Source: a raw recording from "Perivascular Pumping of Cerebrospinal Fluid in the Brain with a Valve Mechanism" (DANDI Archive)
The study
The authors image penetrating branches of the middle cerebral artery in living mice by two-photon microscopy, at two depths (0 and 100 µm), and stimulate the whiskers with air puffs to study the blood-flow response to neural activity. They ask how motion of the arterial wall might relate to movement of cerebrospinal fluid in the spaces around these vessels.

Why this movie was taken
It is one of many recordings in the collection, not chosen for what it shows, and may be uneventful. It is recording 1 of mouse 311 (male C57BL/6JRj, 80 days old), at the upper plane, 0 µm. FITC dye in the blood makes vessel lumens bright, so lumen width reports diameter; fluid around the vessel is not labelled. There is one grayscale panel: the round profile near the centre is the penetrating artery in cross-section, with other vessels around it. Protocol timing: baseline 0 to 30 s, air puffs 30 to 60 s, no stimulus 60 to 89 s. Each of the 178 frames averages 57 raw frames (about 0.5 s), so heartbeat pulsation is not resolved. Contrast is fixed; motion and bleaching are not corrected; comb-like edges are a scan artefact. Scale is not recorded, and the picture may be rotated or mirrored.

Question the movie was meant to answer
Does the diameter of the artery change during or after whisker stimulation compared with baseline, and if so, when and how?

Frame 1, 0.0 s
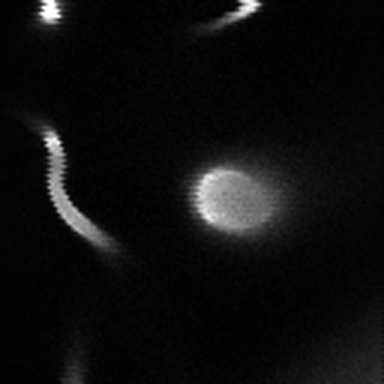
The penetrating artery carries blood from the pial surface down into whisker cortex, and its calibre sets how much flow the tissue below receives. Its wall, endothelium wrapped in ring-shaped smooth muscle, is unlabelled; FITC fills only the plasma, so the edge of the dye marks the inner face of the wall. In other work, resting smooth muscle holds partial tone, and active neurons, astrocytes and endothelium release or relay signals (potassium, nitric oxide, prostanoids, hyperpolarization) that lower its calcium and let the vessel widen within seconds. Outside the wall lies the unlabelled perivascular space, where a moving wall could displace cerebrospinal fluid. The air puffs at 30 s will test how far this artery relaxes and how it recovers.

At the start of baseline the artery is open and perfused: its lumen is a slightly oval, evenly dye-filled disc, probably cut a little obliquely. Blood cells exclude the dye but pass too fast to survive the averaging, and the brighter rim along one side may be cell-poor plasma near the wall, though vessel tilt could also produce it. The narrow curved vessel nearby, probably a capillary or small venule, offers a reference for tissue shift. One frame cannot reveal tone, so this diameter is only the starting point.

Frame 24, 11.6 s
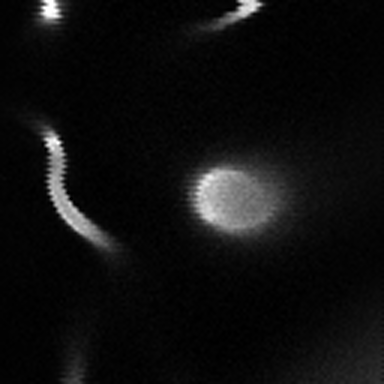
The artery holds its resting calibre through this stretch of baseline, so its smooth muscle is probably keeping a steady balance between contraction and relaxation. The lumen has nearly the same outline at 11.6 s as at the start. Its dim, poorly defined side looks slightly fuller, but that edge is too soft for so small a difference to count as dilation. In other work, resting cortical arteries often undergo slow vasomotion, swings in smooth-muscle calcium and diameter around 0.1 Hz. Twelve seconds is only about one such cycle, and no clear swing appears here, so any vasomotion is either small or not yet sampled.

The neighbouring narrow vessel keeps its course and width, which argues against a large tissue shift. The brighter rim stays on the same side of the artery, which fits a fixed feature such as vessel tilt but does not exclude a stable plasma layer.

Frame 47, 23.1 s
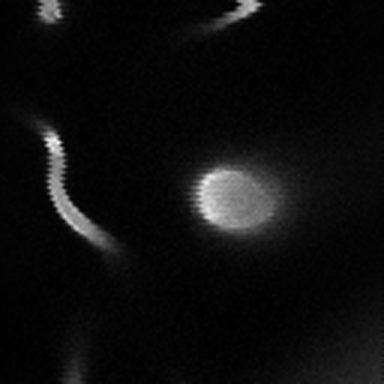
The artery stays at its resting calibre through most of baseline, so its smooth muscle is probably still balancing pressure with steady tone. At 23.1 s the lumen looks very slightly narrower than at 11.6 s, but the difference is about the size of the edge blur and is not a clear constriction. The earlier hint of fullness did not grow into dilation. After 23 s, about two vasomotion cycles, no large swing has appeared, though a few percent could be missed.

The clearest change is in a small vessel cut off at the field edge: its lumen dims between 13.6 and 15.6 s and stays dimmer. Because red cells exclude FITC, more of them probably entered a segment that had been mostly plasma, as capillary flow fluctuates at rest in other work. A slight local focus shift is possible, but the narrow curved vessel holds its course and width, arguing against broad tissue movement. The puffs have not begun, so none of this is a whisker response.

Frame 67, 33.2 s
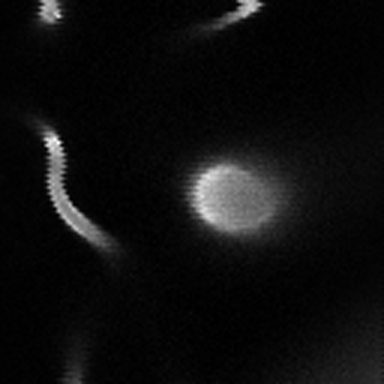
The artery has begun to dilate, so its smooth muscle is probably relaxing in response to the whisker input. The lumen stays near its resting outline through about 32.2 s, edges up by 32.7 s, and by 33.2 s is wider along both axes by about 5 to 6%. The clearest outward step is at the upper margin; the soft-edged and bright-rimmed sides move out less, and the lower margin least. This exceeds the baseline flicker of about 1%, and the narrow curved vessel holds its width and almost its place, so the arterial wall moved rather than the tissue as a whole.

A lag of about 2.5 to 3 s after puff onset fits functional hyperemia in other work, where active neurons and their neighbours lower smooth-muscle calcium and endothelium conducts hyperpolarization upstream toward the surface. Which signal acts here cannot be seen. A vasomotion swing or an arousal response to the puff could also contribute, and later frames must show whether the widening lasts. The expanding wall could press on the perivascular space, but that fluid is unlabelled.

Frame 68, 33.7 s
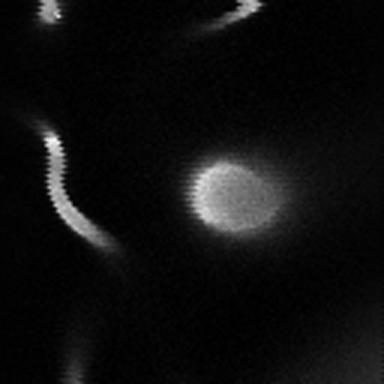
The artery is dilating fast, so the relaxation of its smooth muscle probably continues past the first step rather than ending as a brief flicker. Over this half second the lumen gains another 4 to 5%, at least as much as in the half second before, and stands about 10% above baseline. The upper margin and soft-edged side advance most, the bright-rimmed side follows, and the lower margin hardly moves. The uneven advance could mean that the wall yields more easily, or has more fluid-filled space to move into, on some sides, but oblique sectioning could also produce it. The other vessels do not rise with the upper margin, which argues against tissue drift.

In the narrow curved vessel, the dim core between brighter margins gives way to more even dye. Fewer red cells probably occupied the core in this interval, but one frame cannot separate a flow response from ordinary capillary fluctuation. Its width is nearly unchanged, so the clear calibre change remains in the artery.

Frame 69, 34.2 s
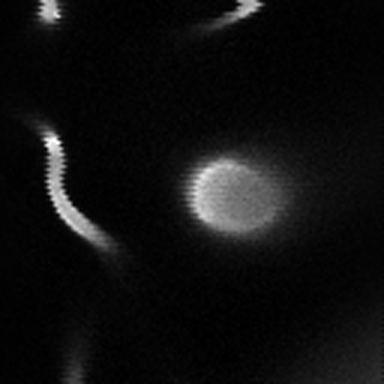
The artery keeps dilating, now about 1 s after the widening was first clear, so its smooth muscle is probably still giving up tone while the puffs continue. The lumen gains about 3% more, mainly along its upper margin, and stands about 13% above baseline; the soft-edged and bright-rimmed sides add only a little. The narrow curved vessel does not follow the upper margin outward, which argues against tissue drift, although a slight change in focus could still alter the soft edge.

Three successive frames of widening fit a building relaxation better than flicker. In other work, sensory-evoked arterial dilation takes seconds to develop (one to three seconds to peak after brief activity, PMC7441569) because smooth-muscle calcium must fall and cross-bridges detach before pressure can stretch the wall. A vasomotion upswing or arousal remains possible.

In the narrow vessel, the dye stays even and its lower stretch becomes somewhat brighter, so the plasma-rich passage that began at 33.7 s continues for at least a second frame. It coincides with the arterial widening, but two frames cannot tell a flow response from ordinary red-cell fluctuation.

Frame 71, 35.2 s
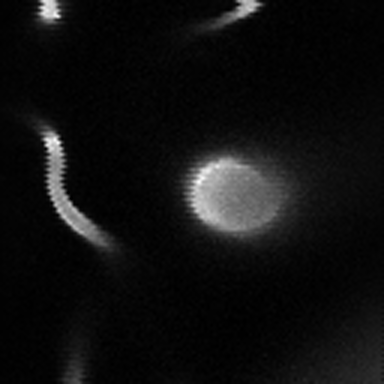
The artery reaches the crest of its dilation about 5 s into the puffs and now holds close to it, so the relaxation of its smooth muscle has probably stopped deepening. The lumen peaks near 16% above baseline at 34.7 s and is still about 15% wider at 35.2 s. Most of the widening came within about 2 s, from 32.7 to 34.7 s, and the lumen has not sprung back, which argues against a brief jolt. It could still be the crest of a slow vasomotion swing or an arousal response. In awake mice whisker puffs likewise evoke an arteriole dilation that peaks within the first 5 s (PMC9780254).

In the narrow curved vessel, the duller core between brighter margins returns by 34.7 s and its lower stretch dims by 35.2 s, while its width and course hold. Red cells have probably refilled the core, so the even dye at 33.7 and 34.2 s was a passing plasma-rich spell. A small focus change could also dim its tapering end, and flow speed cannot be read from this.

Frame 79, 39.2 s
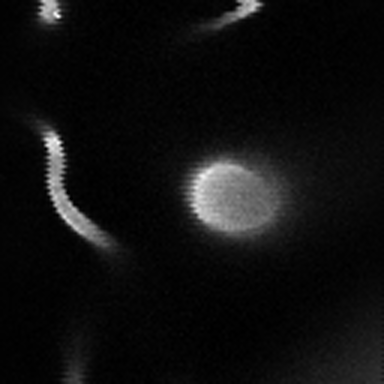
The artery is giving back part of its dilation while the puffs continue, so its smooth muscle has probably begun to regain tone. The lumen stays near its crest until about 36.7 s, then narrows gradually on both axes, from about 15% above baseline to about 11% by 39.2 s. Its upper margin moves inward most and the soft-edged side slightly, while the bright-rimmed flank and lower margin nearly hold. The narrow curved vessel keeps its width and nearly its place, arguing against tissue drift, though a slight focus change could still shift the soft edge. Tone returns more slowly than it was lost: the rise took about 2 s.

In other work, sensory-evoked dilation often peaks early and then declines to a lower plateau as neurons adapt. A myogenic response to wall stretch could also restore tone. The timing equally fits the downswing of slow vasomotion or a fading arousal response to puff onset. The loss is much smaller than the earlier gain, so most of the dilation remains.

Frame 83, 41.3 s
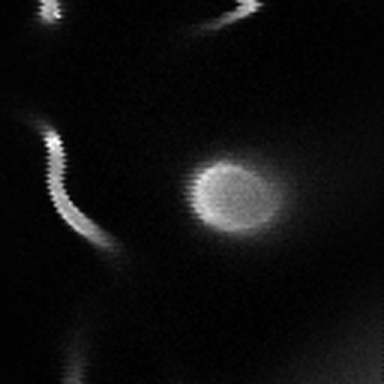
The artery keeps narrowing slowly through this interval, so its smooth muscle is probably still regaining tone. From 39.2 to 41.3 s the lumen goes from about 11% to about 8% above baseline, with the upper margin again moving inward most and the bright-rimmed and lower margins following a little. The narrow curved vessel keeps its width and place to well under a tenth of that calibre, so the narrowing belongs to the artery rather than to tissue motion.

About 11 s into the puffs, half of the dilation has gone although whisker input continues, so the calibre is not being held at a plateau. Adapting neurons that release less dilating signal, a myogenic response to stretch, or the ebb of an arousal response could each explain it. The fall is slow and steady while the rise was fast, unlike the even swings of a regular vasomotion cycle, but one cycle is too little to exclude it. Calibre change still appears confined to the artery among the clearly measured vessels.

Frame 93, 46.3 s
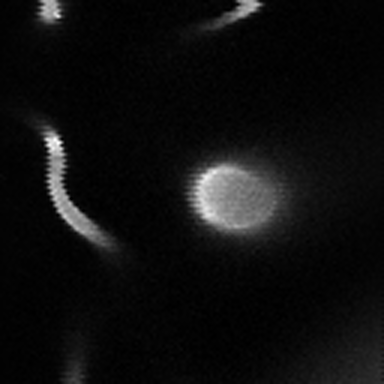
The artery loses more of its dilation while the puffs continue, so its smooth muscle is probably still regaining tone. Between 41.3 and 46.3 s the lumen narrows gradually, from about 8% to about 4% above baseline, and the narrowing is slowing. The upper and soft-edged margins move inward, and the bright-rimmed flank does too. The narrow curved vessel keeps its place and width, so inward movement from several sides fits wall contraction better than tissue drift.

About 16 s into the puffs the artery is close to its resting calibre but still slightly wider. Adaptation of the whisker neurons could withdraw the dilating signals, and a fading arousal response would look similar. A decline lasting more than 11 s from the crest is longer than the roughly 5 s downswing of a 0.1 Hz cycle, which weakens simple vasomotion without excluding slower swings.

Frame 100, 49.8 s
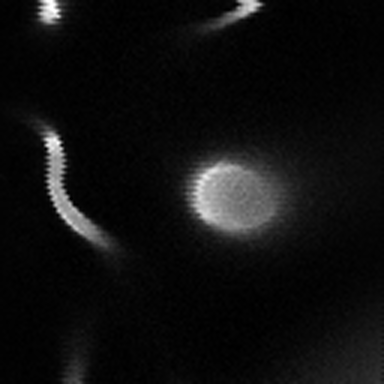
The artery stops narrowing and, at the end of this interval, clearly widens again, so its smooth muscle has probably started to release tone while the puffs continue. From 47.3 to 48.8 s the lumen sits at its low calibre, about 3% above baseline. It then widens over two successive frames, to about 5% at 49.3 s and 8 to 9% at 49.8 s, on both axes. The upper margin leads and the bright-rimmed and soft-edged sides also move out. The narrow curved vessel keeps its width and moves far less, and opposite sides moving apart cannot come from sideways drift.

The artery is therefore not simply settling back to rest as its response adapts. This second widening starts about 19 s into the puffs, some 16 to 17 s after the first began. Renewed neural or arousal drive could reopen it, as could a slow oscillation. In awake mice, 30 s of whisker puffs also produces a late phase of smooth-muscle relaxation, 20 to 30 s after onset, that depends on astrocyte calcium (PMC9780254), but nothing here reports astrocytes.

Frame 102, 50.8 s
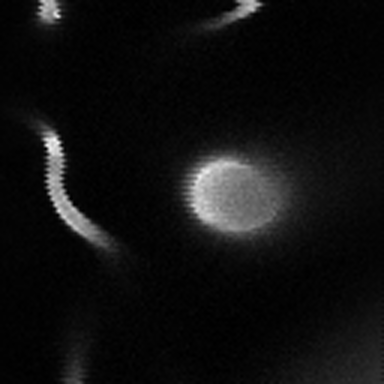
The artery reopens rapidly under the puffs, so its smooth muscle is probably releasing tone again as quickly as it did the first time. Between 49.8 and 50.8 s the lumen goes from 8 to 9% to almost 16% above baseline, which already equals the first crest. Both axes widen: the upper margin moves out most, the soft-edged and bright-rimmed sides by about half as much, and the lower margin hardly at all. The narrow curved vessel shifts slightly away from the artery at the same time, by only about a fifth of the bright-rimmed flank's movement, so most of that movement is wall rather than tissue.

This second dilation begins about 19 s into continuous stimulation, so adaptation alone cannot explain the course. Renewed neural or arousal drive could release tone, as could a slow oscillation. With the two widenings starting 16 to 17 s apart, such a rhythm would be slower than typical 0.1 Hz vasomotion.

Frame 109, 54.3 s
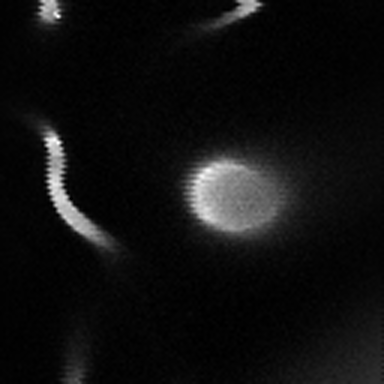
The artery reaches a second crest and then begins to narrow while the puffs continue, so its smooth muscle has probably relaxed as far as it did the first time and is already regaining tone. The lumen peaks near 17% above baseline at 51.3 to 51.8 s, at least as wide as the first crest, and is about 12% above baseline by 54.3 s. The upper margin moves inward most. Again the rise took about 2 s and the fall is slower, so each dilation looks like a discrete relaxation followed by gradual recovery of tone. Renewed neural or arousal drive and a slow oscillation remain plausible.

In the narrow curved vessel, the lower stretch becomes brighter and more even at 54.3 s, while its width and course hold. Fewer red cells probably occupied that segment, as at 33.7 s; such passing changes in plasma content fit ordinary capillary fluctuation and do not show dilation.

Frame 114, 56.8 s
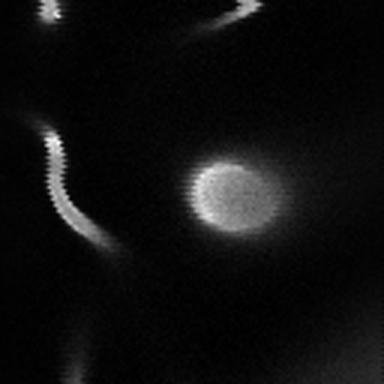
The artery continues to give back its second dilation while the puffs continue, so its smooth muscle is probably still regaining tone. Between 54.3 and 56.8 s the lumen goes from about 12% to about 9% above baseline, narrowing on both axes, after a pause near 12% until about 55.3 s. The upper margin moves inward most and the other margins change little. The narrow curved vessel does not move down with the upper margin, which argues against tissue drift, though a slight focus change could contribute.

Tone has been returning since about 52 s, well before the puffs end at 60 s, so stimulus withdrawal did not trigger it. A waning second drive or the downswing of a slow oscillation would fit.

In the narrow vessel, the lower stretch is still bright at 54.8 s, then dims, and the dull core between brighter margins is clear by 56.8 s, at unchanged width. Red cells have probably refilled the segment, which supports reading its earlier brightness as brief plasma enrichment.

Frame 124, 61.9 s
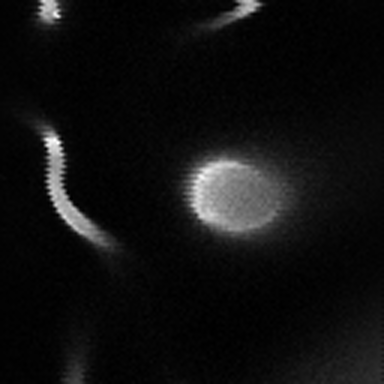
The artery narrows until the puffs end and then dilates a third time, so its smooth muscle probably relaxes abruptly around stimulus withdrawal rather than regaining tone. From 56.8 to 59.9 s the lumen slips from about 9% to about 7% above baseline. It begins to widen between 60.4 and 60.9 s and reaches about 14% by 61.9 s, doubling its dilation in about 1.5 s. The upper margin moves out most and the bright-rimmed and soft-edged sides follow, while the lower margin hardly moves. The narrow curved vessel keeps its width and shifts only slightly, so this is arterial widening.

The timing suggests a response to the end of the puffs, such as an offset response of whisker neurons or arousal at the change. The lag is under 1 s, shorter than the 2.5 to 3 s after puff onset, so a drive that began just before the end, or another slow swing, remains possible. The duller core and more continuous bright rim at 61.9 s probably reflect cell-poor plasma near the wall, though a focus change could look similar.

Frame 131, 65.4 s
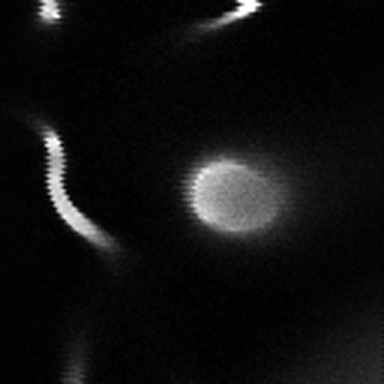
The artery crests and starts to narrow again about 5 s after the puffs end, so its smooth muscle has probably passed its third relaxation and is regaining tone. The lumen peaks near 17% above baseline at about 62.9 s, as wide as at the two earlier crests, and is back to about 12% by 65.4 s. The upper margin moves in most and the other margins change less. A full-sized dilation after the last puff strengthens a response to stimulus offset or to arousal, since continuing whisker input cannot have carried it. The rim is less continuous again, so its earlier completeness was passing.

In the small vessels, the angled segment at the field edge brightens by 64.9 s and further by 65.4 s, when the lower stretch of the narrow curved vessel also becomes brighter and more even, at unchanged width. Plasma probably replaced red cells in both, either through a shared feeding path or by coincidence. A focus shift could contribute, but the artery does not brighten with them to the same degree, which argues against a general rise in dye signal.

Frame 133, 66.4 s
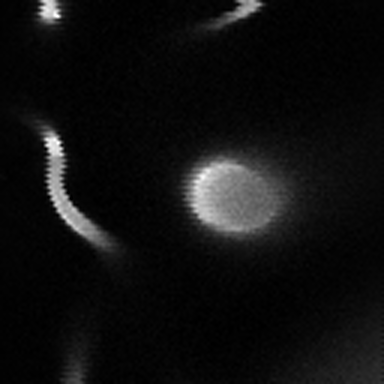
Red cells are probably refilling the two small vessels that had briefly carried mostly plasma, while the artery's smooth muscle holds its tone. The lower stretch of the narrow curved vessel starts to dim at 65.9 s and by 66.4 s again shows a dull core between brighter margins, at unchanged width and course. The angled segment at the field edge is still bright at 65.9 s, then dims clearly by 66.4 s. Having brightened first, it dims last, so a shared feeding path remains possible but the two are not in step. The short vessel at the same field edge dims at 65.9 s and recovers by 66.4 s, which argues against one focus or dye change affecting all of them.

The artery's margins stay within edge blur, its soft side merely looking more diffuse. About 6 s after the puffs, it shows no distinct constriction or further dilation, so these second-long plasma swings need no calibre change in the artery.

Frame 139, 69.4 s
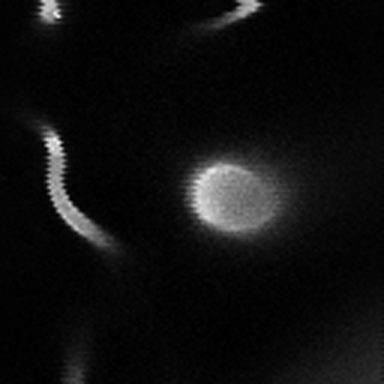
The artery keeps losing its third dilation about 9 s after the puffs end, so its smooth muscle is probably regaining tone. From 66.4 to 69.4 s the lumen narrows from about 13% to 8 to 9% above baseline, on both axes, and already stands near 10% at 68.4 s. The upper margin moves inward most, the soft-edged side somewhat, and the lower margin and bright-rimmed flank little. The narrow curved vessel keeps its width and almost its place, which argues against tissue drift, though a slight focus change could contribute.

The pace resembles the two earlier declines, which took place under continuing puffs. Recovery of tone therefore seems to follow each dilation at a similar speed whether or not stimulation persists, as expected if dilating signals fade after a brief drive. The downswing of a slow oscillation would look similar.

The narrow vessel keeps its duller core and brighter margins for most of the interval at unchanged width, so red cells probably still occupy it. This supports reading its brightness at 65.4 s as a brief plasma-rich passage.

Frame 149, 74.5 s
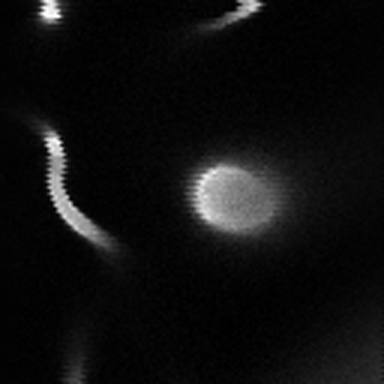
The artery continues to narrow slowly about 14 s after the puffs end, so its smooth muscle is probably still regaining tone. By 74.5 s the lumen has lost roughly another 4% on both axes and stands about 5% above baseline: the upper margin and bright-rimmed flank sit further in, the lower margin moves slightly, and the soft-edged side nearly holds. The narrow curved vessel does not account for the flank's movement, which argues against tissue drift, though slight defocus could contribute.

The narrowing has run steadily since the crest at about 63 s, so it could reflect slow clearance of dilating signals or the downswing of a slow oscillation. The earlier swings under continuous puffs keep both possible.

In the narrow vessel, the lower stretch becomes more even at unchanged width, and the short vessel at the field edge brightens sharply by 74.5 s. Both probably carry more plasma and fewer red cells at that moment; the artery does not brighten with them, so a general rise in dye is unlikely.

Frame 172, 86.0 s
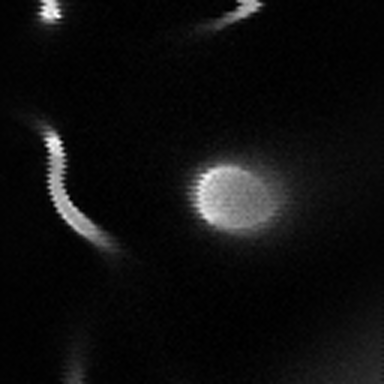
The artery has given back most of its dilation and settles slightly above its resting calibre 15 to 26 s after the puffs end, so its smooth muscle has probably recovered much but not all of its resting tone. From 74.5 s the lumen narrows a little further, to about 3% above baseline at 77.5 s, drifts up to about 5% near 80 s, and stays at 4 to 5% through 86.0 s. These last movements are only about 2%, close to edge blur, and no margin moves distinctly. The narrow curved vessel keeps its width and nearly its place.

No further full-sized widening appears. The three crests, near 35, 51 and 63 s, were 17 and then 11 s apart, so the intervals were uneven, and the large swings fade within 15 s of the puffs ending. A regular oscillation fits that poorly. Repeated drive from whisker neurons or arousal, at puff onset, during the puffs and at their end, fits better, but one recording cannot prove it.

The angled segment at the field edge brightens briefly around 77.5 to 78.5 s, and the dull core of the narrow vessel comes and goes. Red-cell content in both therefore probably keeps fluctuating without a matching change in arterial calibre.

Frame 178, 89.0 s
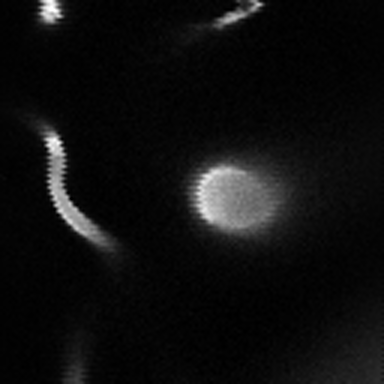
The artery ends the recording slightly above its resting calibre, so its smooth muscle is probably holding most of its recovered tone 29 s after the puffs. From 86.0 to 89.0 s the lumen eases from about 5% to 3 to 4% above baseline, a change near edge blur; the upper part of the soft-edged side looks hazier, too little to call further constriction. Over the whole movie the artery dilates three times by about 16 to 17%: from about 2.5 s after puff onset, again at about 49 s under continuing puffs, and again within 1 s of their end. Each time it widens in about 2 s and narrows more slowly. This fits smooth-muscle relaxation driven at puff onset and probably at puff end, but a single trial cannot exclude arousal or slow vasomotion, and the accompanying fluid movement was never visible.

In the angled small vessel at the field edge, a dark core opens between bright margins from about 87.5 s and persists. Blood cells excluding the dye probably linger there, perhaps moving slowly, since fast cells would average out, though a focus shift could contribute.

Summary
The penetrating artery feeds whisker cortex. Its smooth muscle sets its calibre, seen here as the width of the FITC-filled lumen. Through baseline the lumen held steady to within 1 to 2%. It then dilated three times, each time by 16 to 17%. The first widening began at about 32.7 s, some 2.5 s after the puffs started, and crested at 34.7 s. The artery then narrowed to about 3% above baseline by 47 to 49 s although the puffs continued. The second widening began at about 49 s and crested at 51.3 to 51.8 s. The third began within 1 s of the end of the puffs, from about 7% above baseline, and crested near 62.9 s. Each rise took about 2 s and each fall was slower. The lumen ended 3 to 5% above baseline.

In other work, active neurons and their neighbours lower smooth-muscle calcium, letting pressure stretch the wall. That probably happened here, but no signalling molecule, wall or perivascular fluid was visible.

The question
Yes: the artery widens during whisker stimulation and again just after it. Relative to baseline it is about 16% wider at 34.7 s, 17% at 51.3 s and 17% at 62.9 s, on both axes, against a baseline scatter of about 1%. It is not held wide throughout: it falls to about 3% between the first two crests and about 7% before the third. The narrow curved vessel keeps its width and moves by only about 1% of the arterial diameter, so tissue drift does not explain this. The movie answers clearly that calibre changes and when, but only partly why. Repeated trials with sham puffs and behavioural recording would be needed to assign each dilation to whisker input, arousal or slow vasomotion. Other recordings in the set help: two more from this mouse dilate soon after 32 s and again during the puffs but show no dilation at puff end, whereas two other mice do widen just after 60 s. One of those two mice also swings by about as much before any puff, so spontaneous dilation must be considered.

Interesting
First, the artery dilates repeatedly under continuous puffs, and once more at their end. In awake mice, smooth-muscle calcium falls twice during 30 s of whisker puffs, early and again at 20 to 30 s, and the late phase of dilation depends on astrocyte calcium (PMC9780254). That could underlie the second dilation, while neuronal offset firing or arousal could drive the third; movement and arousal are strong drivers of vessel diameter in awake mice (PMC8802326). The uneven crest intervals, 17 and 11 s, argue against a regular oscillation. I am sure of the course and unsure of the causes. Neuronal and astrocyte calcium with pupil and whisker video, plus varied puff durations, would separate them.

Second, the wall moves unevenly. At every crest the upper margin moves out about five times as far as the lower one, and the bright-rimmed and soft-edged sides fall between. The same mouse's third recording, where the field appears turned by about 180 degrees, shows the opposite image margin leading, so the bias seems to belong to the tissue rather than the scan. Spaces around brain arteries are often eccentric (PMC6585017), so the artery may bulge toward the side with more fluid, or be tethered opposite. I am fairly sure of the asymmetry and unsure of its cause, since a slanted vessel could also shift as it widens. Labelling the wall and perivascular fluid and imaging a z-stack would test it.

Third, the neighbouring small vessel shifts very slightly away from the artery at each crest. The dilating artery may push on the surrounding tissue, as models with compliant brain predict (PMC7441569), but the shift is smaller than one original pixel and whole-field motion could produce it. The small vessels also brighten and dim independently of arterial calibre, and the angled segment shows a dark core from about 87.5 s, so red-cell content probably fluctuates. Finer sampling and fast line scans would test both.

